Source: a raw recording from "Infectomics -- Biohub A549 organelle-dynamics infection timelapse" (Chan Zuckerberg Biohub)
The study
Live A549 human lung adenocarcinoma cells carrying fluorescent reporters are filmed in 3D on Mantis, a correlative label-free and light-sheet microscope, in three conditions: uninfected, dengue virus (MOI 5) and Zika virus (MOI 5). Each condition has 81 fields from one well with this marker. Fields of one well can overlap, so they are not independent replicates.

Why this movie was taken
It is one field of the dengue well in a systematic collection, not chosen for what it shows; it may be uneventful. Left panel: fluorescence, green = CAAX-mScarlet (plasma membrane), magenta = H2B-IFP (nucleus). Right panel: label-free phase of the same field, one plane. There are 11 frames, 120 min apart, from 5 h to 25 h after infection (taking the archive's 'hours post perturbation' as the first frame); 0.260 µm per pixel. Fluorescence is a projection that may not span the cells' whole depth, reduced in size, with gamma 0.7 and fixed contrast; the brightest parts can saturate. Bleaching, drift and focus were not corrected. No channel reports which cells are infected.

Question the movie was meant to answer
What, if anything, changes in the cells' membranes, nuclei, shape and number over this period in the dengue-exposed well, and does it differ from uninfected or Zika-exposed wells?

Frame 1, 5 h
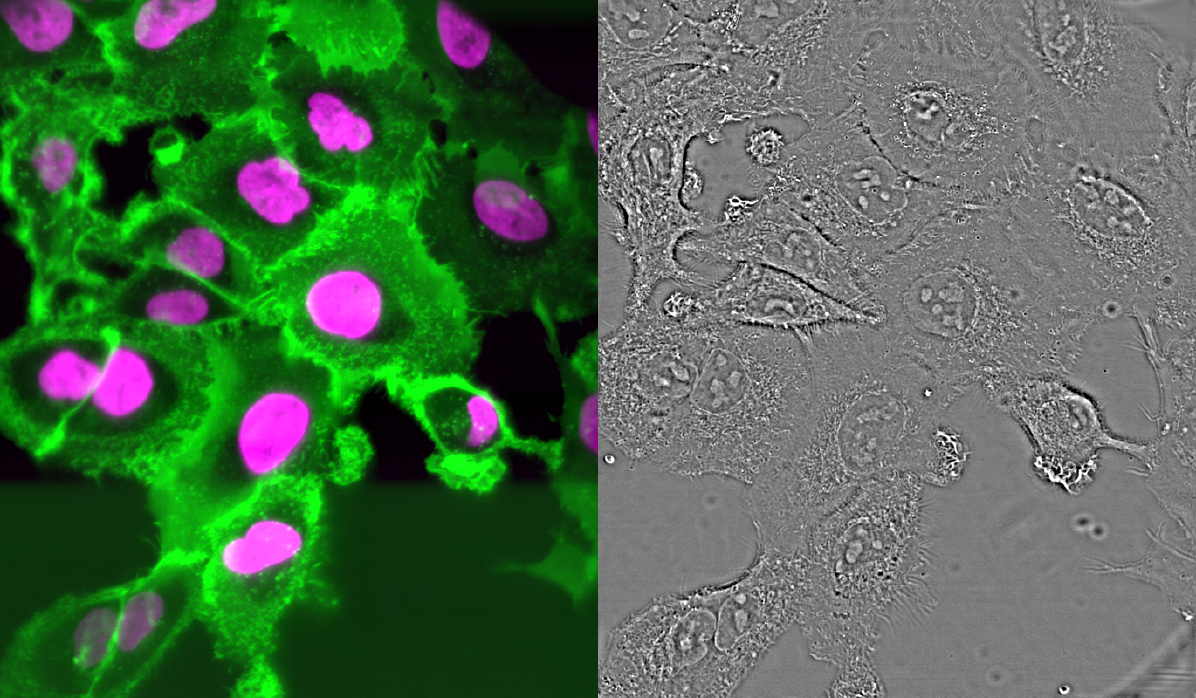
These A549 cells form a thin, incomplete epithelial sheet. CAAX-mScarlet, anchored by its lipid tail to the inner face of the plasma membrane, outlines borders, ruffles and fine protrusions, while H2B-IFP marks chromatin. Known dengue biology is that virus enters by endocytosis, fuses from acidified endosomes and copies its RNA in remodelled ER membranes, with new particles generally released from about half a day onward. Neither reporter sees those steps, so the movie tests only downstream effects: rounding, blebbing, nuclear condensation, lost division or death.

At 5 h most cells look healthy and interphase: they are flat and well spread, with clear nucleoli in phase and no mitotic figures. Nuclear outline already varies. Most nuclei are smooth ovals, but two upper neighbours have lobed, clover-like nuclei and the bright lower cell's nucleus is waisted, so irregular nuclei are part of this population's starting state. Spiky edges and surface puncta, probably microspikes and short microvilli, suggest active cortical actin. Two pairs of nuclei, each with a membrane line across or between them, may be recent daughters or just close neighbours. H2B brightness varies severalfold, most likely from unequal reporter expression.

One cell at the gap is more contracted, with a crescent nucleus pressed to one side of granular cytoplasm and a heavily ruffled lobe. Ruffling or early stress could explain it, and so early it cannot be assigned to virus.

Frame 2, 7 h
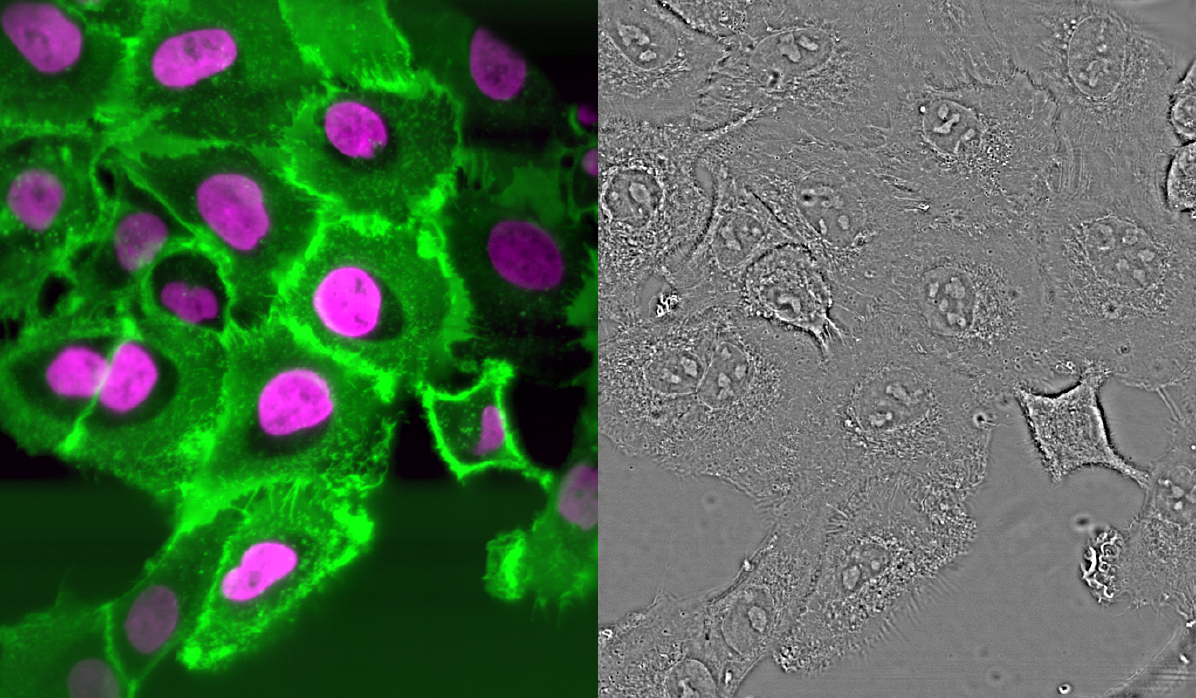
The cells are mainly crawling and re-spreading, as a motile epithelial line does when it has free edge. The upper-left gap has largely closed as neighbours extended into it, and the central cell's compact ruffled lobe has given way to a broader, fringed margin. The small cell at the gap has lost its ruffle and is now pulled into four corners with concave sides, which suggests cortical contraction between a few anchoring points. Its nucleus remains narrow and off-centre but not fragmented, so active remodelling now fits better than early death.

One of the two slender cells on the left has shortened into a compact body trailing thin fibres, probably retraction fibres left at old adhesions; its chromatin is not condensed into a mitotic figure. The lower-left nuclei have moved apart, supporting two separate cells. Two rounded cells at the right edge may be new daughters, but division was not seen.

The two lobed upper nuclei have become much smoother ovals as their cells spread, so those lobes were mechanical or otherwise reversible rather than the start of death. The bright lower nucleus keeps its waist. No clear virus effect is visible.

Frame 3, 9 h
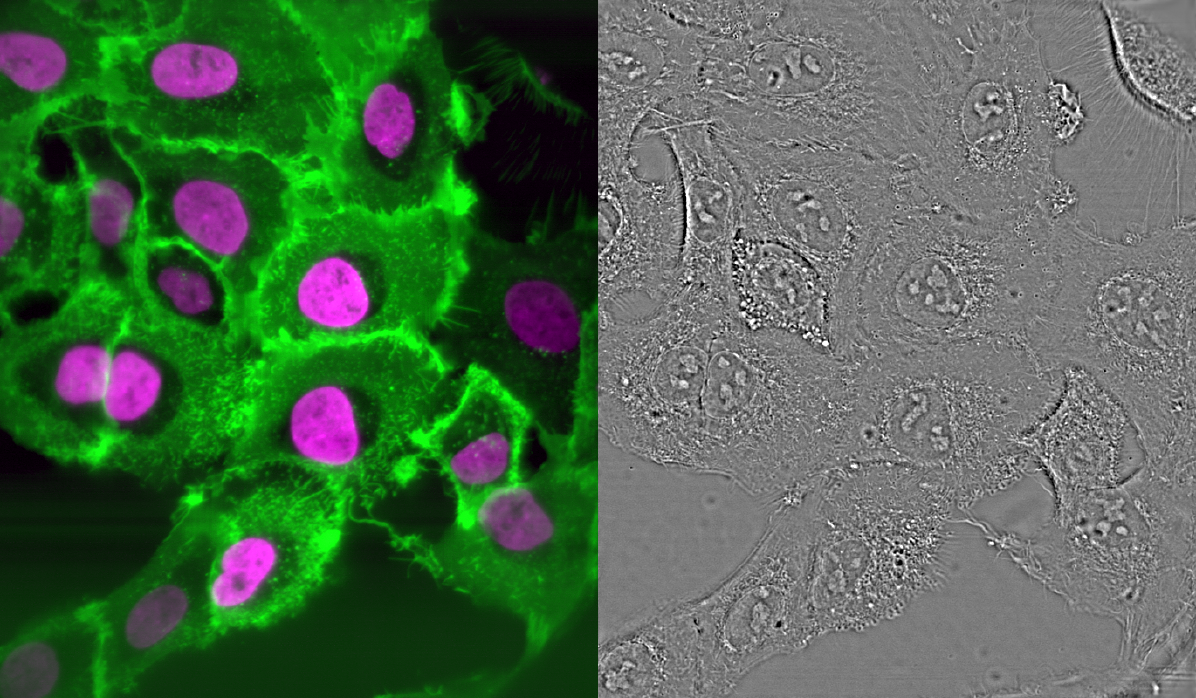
The sheet keeps rearranging by adhesion and contraction, with no visible cell death. The small four-cornered cell at the lower-right gap has relaxed: its concave sides have eased, its squeezed nucleus is now a smooth oval, and it touches the lower-right neighbour, whose nucleus has moved in close. This supports reversible mechanical shape change. A membrane thread across what remains of the gap is probably a tether left as cells separated.

Elsewhere the tension pulls cells apart. The dim cell at the upper right no longer occupies its place, and a thick, rounded cell edge there trails a fan of retraction fibres over bare substrate. It probably shrank back, though mitotic rounding is possible because its chromatin lies outside the view. The upper-left gap has reopened beside a taut, arched edge, so that closure was temporary.

The compact left cell remains small and has a beaded margin, but its nucleus is intact. The bright lower cell has become more granular in phase, while its nucleus simply keeps the waist it has had since 5 h. Stress, vesicle traffic or early infection could explain the granules; the reporters cannot decide.

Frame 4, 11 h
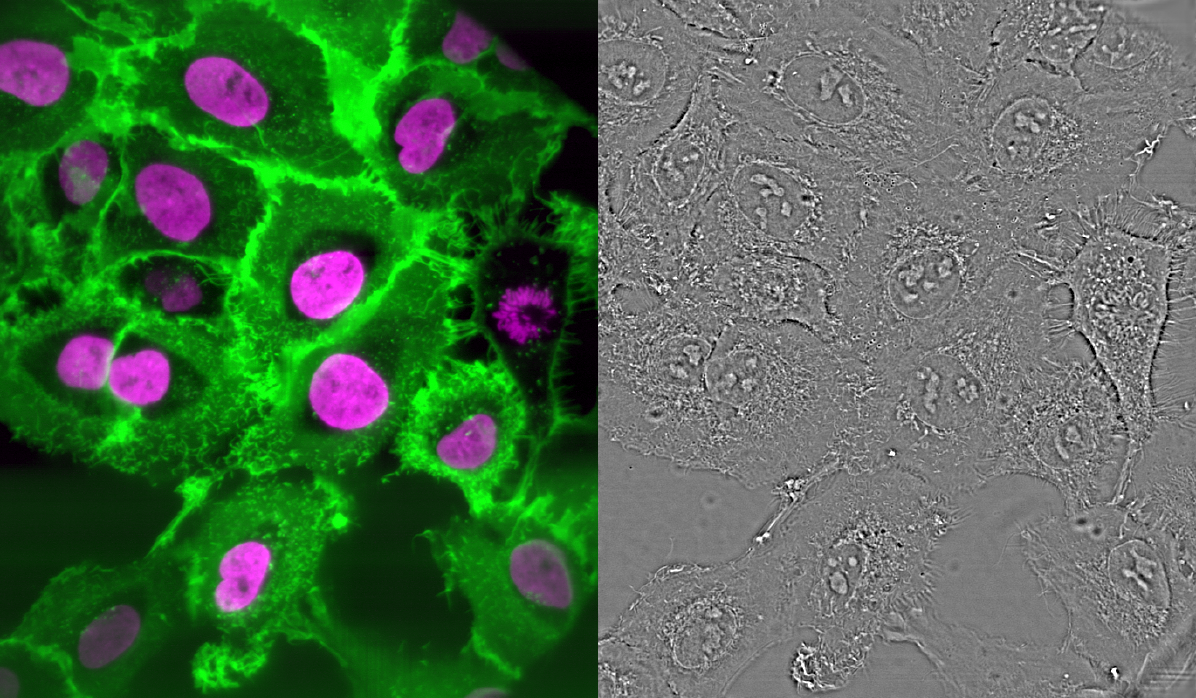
The dim cell at the right edge has entered mitosis, the first division caught directly. Its smooth interphase nucleus has become a ring of condensed chromosome arms around a clear centre, and its nucleoli are gone. This is a prometaphase rosette, probably seen along the spindle axis. The cell has pulled in its margins but is not yet round, staying tethered to neighbours by retraction fibres, which in other cells help orient the spindle and guide re-spreading. This cell at least can still pass into mitosis in the dengue well, though its infection status is unknown.

At the upper right, two close nuclei now lie where the rounded edge was. This shifts my 9 h reading from shrinkage toward mitotic rounding, although the division was not seen.

The small cell at the gap has parted from its lower-right neighbour and regained a ruffled rim, while the bright lower cell has a new ruffled lobe. The compact left cell has lost its beaded margin and flattened, so its stress looks reversible. No cell is visibly dying.

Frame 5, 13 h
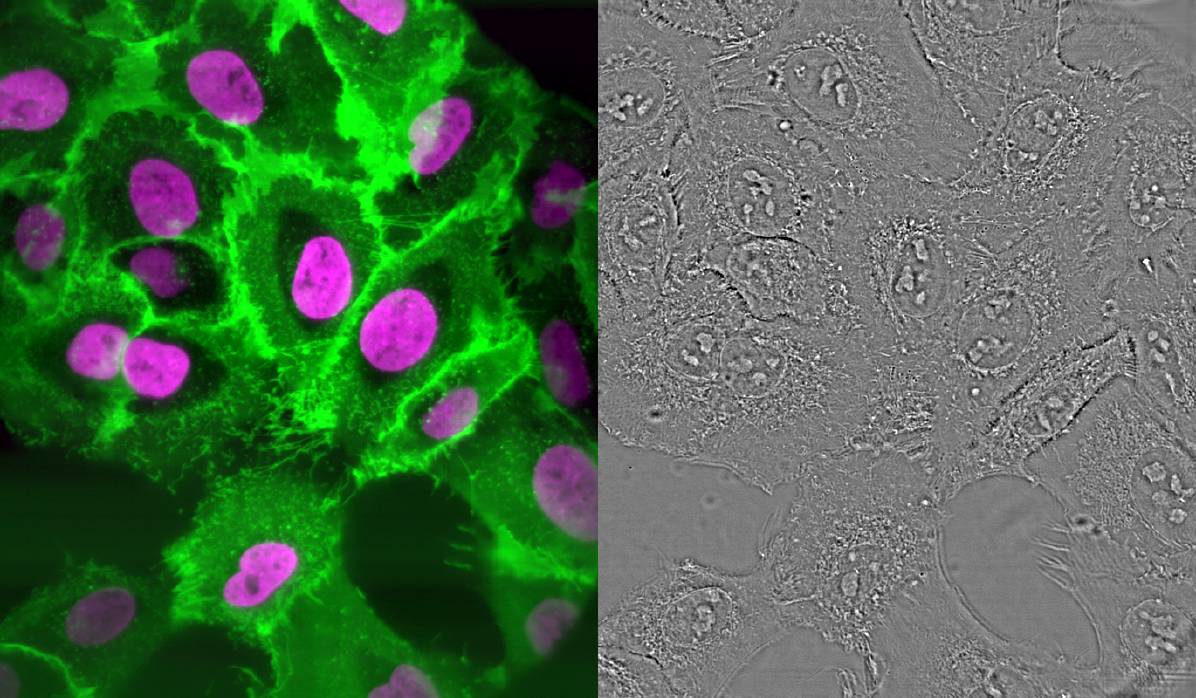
The dividing cell has very probably completed mitosis and its daughters are re-spreading. Its prometaphase rosette is gone, the gap beside it has closed, and two dim nuclei now lie apart along the right edge, each with nucleoli again; the lower is a smooth oval, the upper slightly dented. Each carries a little over half of the H2B total the parent nucleus had at 9 h, as daughters should. The upper one could instead belong to the close pair seen at 11 h, because anaphase fell between frames. If these are the daughters, this cell progressed from prometaphase to separated G1 cells in under two hours, so the spindle, cytokinesis and nuclear reassembly worked. Whether it was infected is unknown.

The small cell at the gap has swapped its ruffled rim for a taut, elongated body with sharp corners, probably stretched between new attachments; its nucleus remains intact. The bright lower cell has lost its ruffled lobe and now spreads against the sheet above, though its nucleus is still indented. The remaining gap has a smooth, rounded margin, suggesting contractile edge tension. At the upper right the close pair's nuclei have gone, probably by migration, and a thin, fibrous lamella behind a ridged cell border takes their place, so the substrate there stays covered; the dark corner lies beyond the fluorescence coverage. No cell is visibly dying.

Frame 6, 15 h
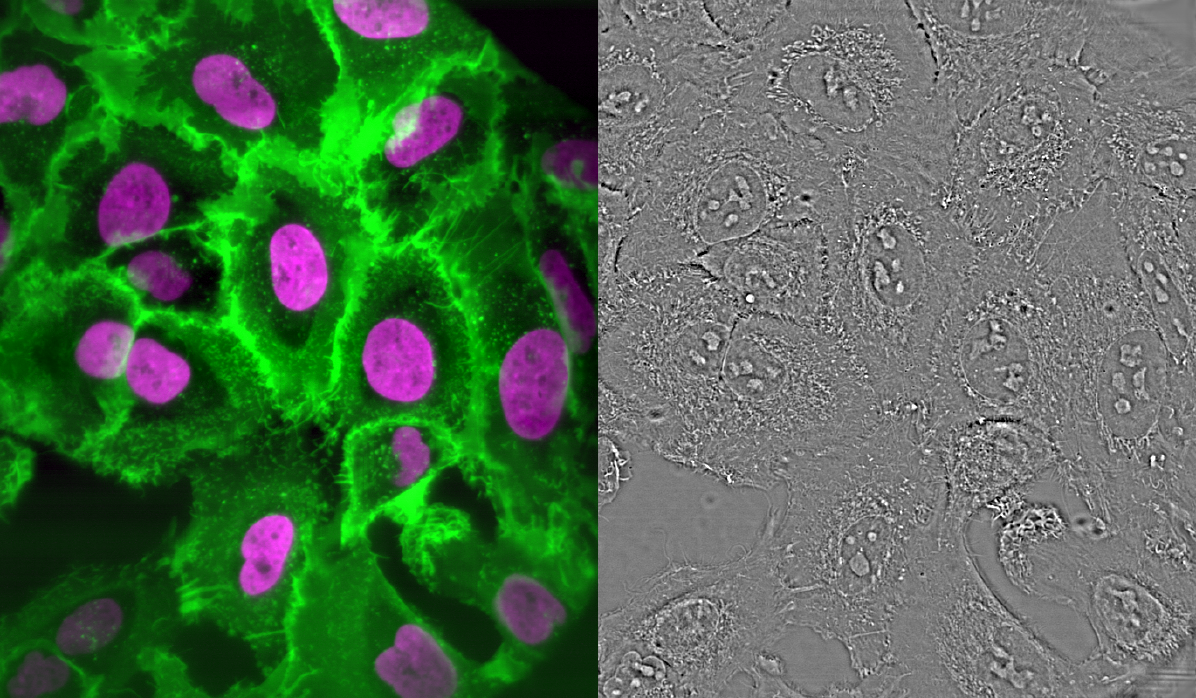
The small cell at the gap has pulled in its stretched ends and pushed out a heavily ruffled lobe, joined to the body by a bright, narrow neck. Its nucleus has been squeezed from an oval into a crescent, while CAAX-positive puncta, perhaps endosomes or surface folds, have gathered beside it. This nearly repeats its 5 h shape, so it is probably cycling between contraction, protrusion and spreading rather than deteriorating. Its chromatin is neither fragmented nor strongly condensed.

Neighbours on the right have shifted up along the sheet, one filling the space the stretched cell left, while the upper-right corner stays covered by a thin lamella. The bright lower cell looks less granular and less spiky, against steadily worsening stress, although its nucleus stays indented. Several other nuclei are notched too, as some were at 5 h. Crowded perinuclear organelles, mechanical squeezing or ordinary A549 irregularity could do this; viral replication membranes are possible but untested here. A compact, ruffled cell or lobe has appeared at the left gap. No death is visible.

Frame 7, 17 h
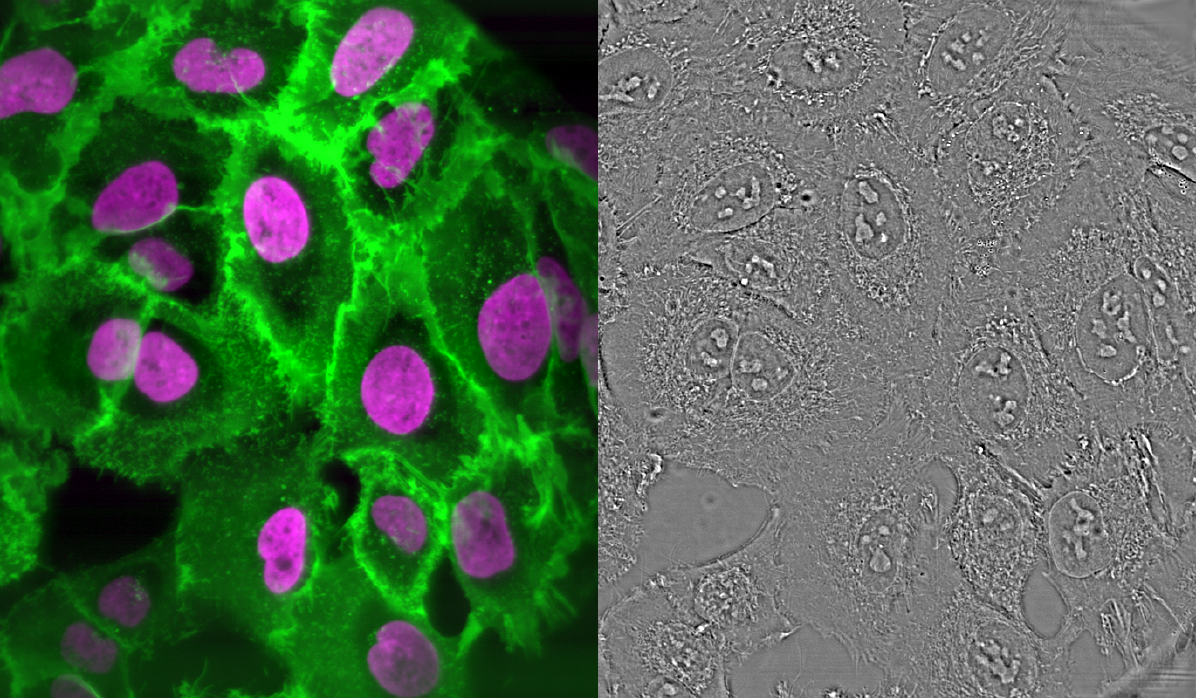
The small cell at the gap has completed another contraction-to-spreading cycle: its ruffled lobe is gone, it has flattened into a polygon against its neighbours, and its crescent nucleus is a smooth oval again. This recovery strengthens the reading of reversible squeezing over deterioration. The lower-right neighbour has moved up beside it, leaving only small, smooth-edged holes. The compact cell or lobe at the left gap has also spread, narrowing that opening. Free edges are mostly advancing, and the spiky, fibre-strewn border right of the central cell has become a straighter, continuous line, probably as neighbouring membranes came into closer apposition.

Nuclear deformation keeps shifting from cell to cell rather than building up across the sheet. The upper-right nucleus, clover-shaped at 5 h and notched again since 11 h, is lobed with CAAX-positive threads crossing it in projection. The upper-left one has bent into a sharp notch, while the bright lower one keeps its old waist. Others nearby stay smooth. Crowded perinuclear organelles or cytoskeletal pressure could indent them; dengue-remodelled ER is only one candidate, and uninfected fields of this experiment contain lobed nuclei too. Nucleoli persist, and no mitosis or death is visible.

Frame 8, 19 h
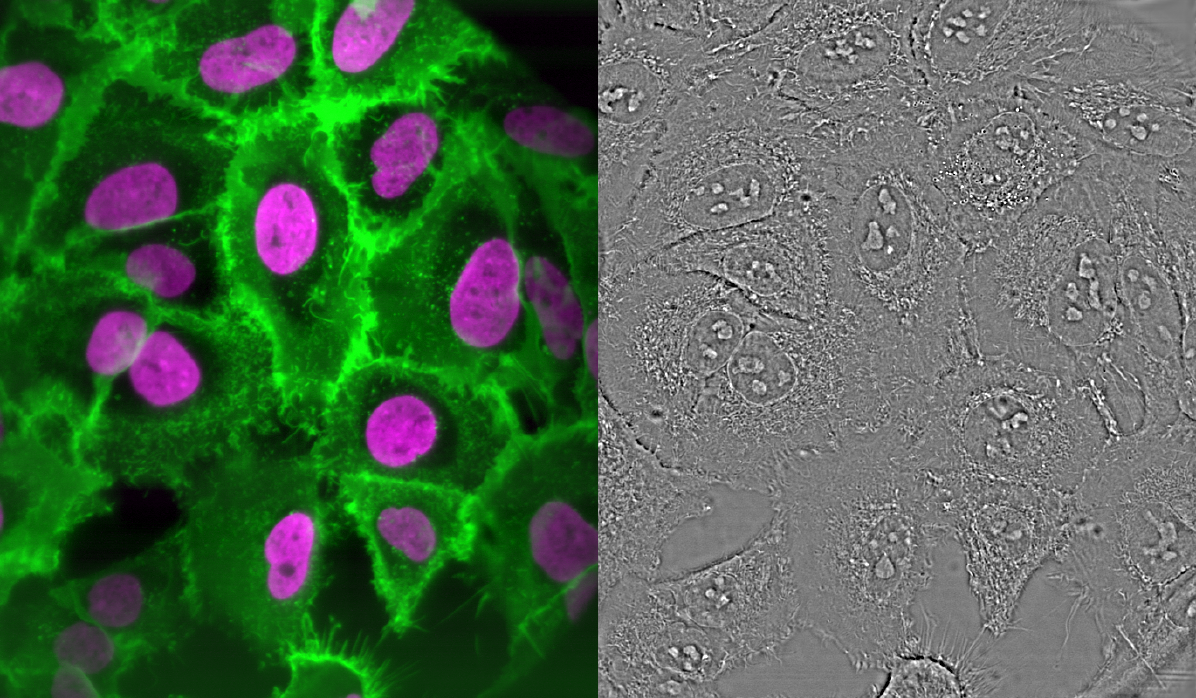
The sheet is exchanging neighbours while its lower edge comes apart. The cell above the small gap cell has withdrawn the wedge it held between the central and right-hand cells. Its upper border is now a fringed arch, its nucleus is rounder and has shifted down, and the right-hand cell has spread in to meet the central cell directly. Contraction at the old border plus crawling by the neighbour probably drove this swap, with contact maintained.

Below, the 17 h closure has failed: the lower-right neighbour has apparently moved away, and the small cell now tapers to a fibre-tipped point over bare substrate. At the bottom edge, a thick, rounded cell margin has appeared with radiating retraction fibres. Mitotic rounding is possible, as at 9 h, but so are contraction or early death, because its chromatin is mostly out of view.

The upper-left nucleus has lost its sharp notch, so that deformation was reversible, while the upper-right and bright lower nuclei remain indented. No death is visible.

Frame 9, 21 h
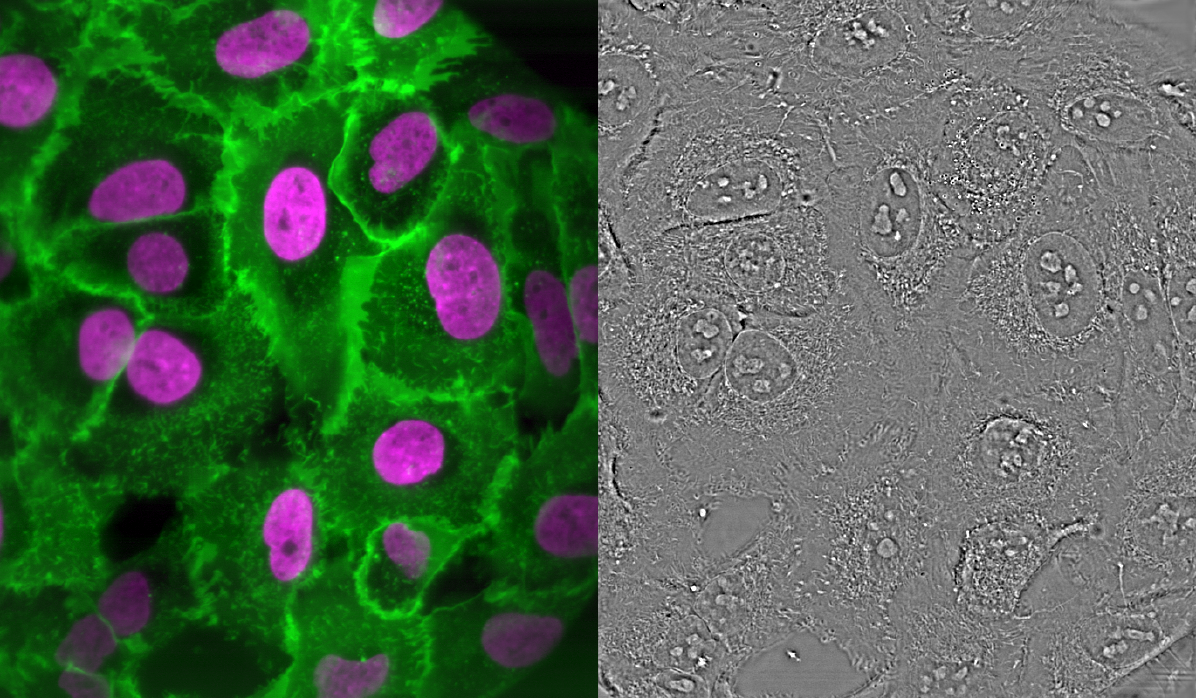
The contracted cell at the bottom edge has re-spread, which argues against my 19 h suggestion of early death. Its thick rim and radiating fibres have given way to a flat cell filling much of the lower opening, with an intact, kidney-shaped interphase nucleus. Contraction and recovery fits best, but a division with the second daughter out of view remains possible.

The small gap cell has contracted again: it has withdrawn its fibre-tipped point, rounded its body and raised a ruffled arm to one side, while its nucleus is once more squeezed off-centre. This resembles its 5 h and 15 h states, supporting recurrent contractility over progressive injury.

The central cell's border with its right-hand neighbour has become a broad, bright CAAX band with a serrated edge, probably one lamella overlapping the other and stacking two membranes. The upper-right cell has drawn into a smooth outline with its nucleus still notched. No mitosis or death is visible.

